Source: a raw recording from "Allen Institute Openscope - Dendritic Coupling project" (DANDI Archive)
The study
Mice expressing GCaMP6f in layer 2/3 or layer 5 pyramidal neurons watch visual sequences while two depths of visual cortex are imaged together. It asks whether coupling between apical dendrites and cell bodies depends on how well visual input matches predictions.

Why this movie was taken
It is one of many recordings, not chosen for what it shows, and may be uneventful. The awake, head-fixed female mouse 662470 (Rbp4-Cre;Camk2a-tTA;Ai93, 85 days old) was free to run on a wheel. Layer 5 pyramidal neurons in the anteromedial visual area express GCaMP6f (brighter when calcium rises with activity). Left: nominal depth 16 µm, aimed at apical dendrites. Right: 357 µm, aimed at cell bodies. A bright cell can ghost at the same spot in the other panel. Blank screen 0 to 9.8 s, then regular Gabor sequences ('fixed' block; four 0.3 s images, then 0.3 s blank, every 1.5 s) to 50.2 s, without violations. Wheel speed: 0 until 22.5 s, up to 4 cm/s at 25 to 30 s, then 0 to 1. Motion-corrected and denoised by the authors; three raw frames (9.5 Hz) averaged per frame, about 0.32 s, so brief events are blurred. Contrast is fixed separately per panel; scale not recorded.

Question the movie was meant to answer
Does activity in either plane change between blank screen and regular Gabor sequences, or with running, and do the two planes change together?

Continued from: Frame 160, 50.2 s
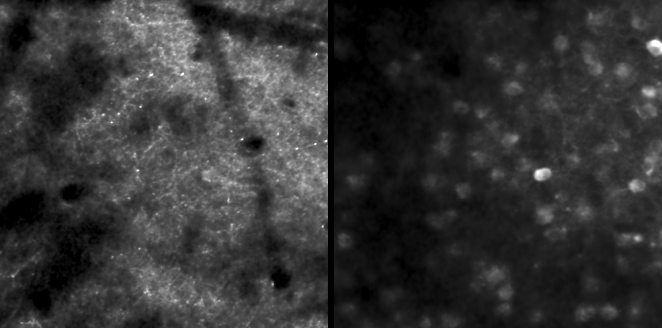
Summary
Layer 5 pyramidal neurons can join two input streams: inputs near the soma drive spikes, and, from other work, layer 1 tufts receive feedback. Back-propagating spikes and dendritic calcium spikes can link the two compartments. GCaMP6f shows the resulting calcium, not the spikes or their direction of travel.

During the blank, single somata fired in turn, the largest flare coming at about 2.8 to 3.2 s with proximal dendrites lit. Gabor sequences began at 9.8 s and sparse firing continued. Several widely spaced somata flared almost together at 20.2 to 20.8 s, before running. About a second after running began, at 23.4 to 23.7 s, both planes brightened diffusely for about a second; through the rest of the run small groups took turns, with one clear superficial branch event at 28.1 to 28.4 s. From about 32 s, thin superficial branches lit up one after another, some at 36.0 to 36.3 s with no visible somatic partner. Dense two-plane episodes came at 33.8, 42.0 and, largest, 43.2 to 43.6 s, the last with a diffuse rise of about a tenth or more in both planes. Most events faded within one or two seconds, somata usually more slowly than thin processes.

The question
The movie answers this partly. Mean signal in neither plane changed from blank to Gabors (less than 0.2% of raw counts, within its ordinary fluctuation). Flares did not follow sequences reliably; both planes were quiet at 45.8 to 46.4 s. Superficial activity was marginally higher 0.3 to 0.9 s into sequences, but arbitrary repeat periods matched that size about one time in twenty, so weak locking stays undecided. Running brought a short shared rise near its onset, not a lasting one: the background had returned to its usual level while the mouse ran fastest. Comparable or larger rises came at 32.8 and 43.6 s with the mouse nearly still. A bout in another recording of this mouse also gave no sustained rise.

The planes do change together. Their diffuse background is tightly correlated (r about 0.9), as in four other recordings, and the amount of local activity covaries after slow trends are removed (r 0.57; 95% of time-shifted comparisons fall below 0.22). Shared neuropil activity is the likely biological reading, but optical crosstalk, blood flow or slight focus changes could add to the diffuse part. Ghosts of bright somata reached about a tenth of the deep signal.

This does not show that a given branch and soma belong to one neuron. A long branch that rose with one soma at 42.6 to 42.9 s had flared at 39.8 s while that soma was silent; an edge process and a distant cell that matched at 44.2 s each fired earlier alone. One short blank and one running bout leave subtle average effects undecided.

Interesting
First, superficial branches flared without a visible soma, as at 36.0 to 36.3 s. In V1 only 1.4% of tuft events lacked a somatic event, while about 40% of somatic events failed to reach the tuft [PMC6974354]. A parent soma outside the deep plane is therefore more likely than a tuft firing alone. I am confident of the branch events but not their origin. Tracing sparsely labelled neurons and imaging trunk, tuft and soma together would separate these.

Second, branch-sized superficial events became more frequent: about 0.3 to 0.5 active patches per frame before 32 s, 2.2 from 32 to 42 s and 4.3 after 42 s. Familiarity with the sequence, a post-running state, arousal or a slow drift of the focal plane onto more branches could explain this; the plane's fine pattern did change slightly. A recording of the same mouse three days later was already active superficially in its blank, which weakens a simple build-up with exposure. Counting events across long, repeated blocks with pupil, wheel and focus records would test it.

Third, one bent branch fired twice, at 37.2 to 37.6 and 43.2 to 43.6 s, each time with the same deep cell group, which also fired once without it. This is the best candidate pair here, with low confidence from two events. By contrast, an adjacent pair of somata flared together at 13.9 and 20.5 s but separately at 0, 2.2, 16.4, 23.4 and 38.2 s, so proximity gives no reliable co-firing. Longer recordings with correlations against shuffled data, after neuropil correction, would test both.

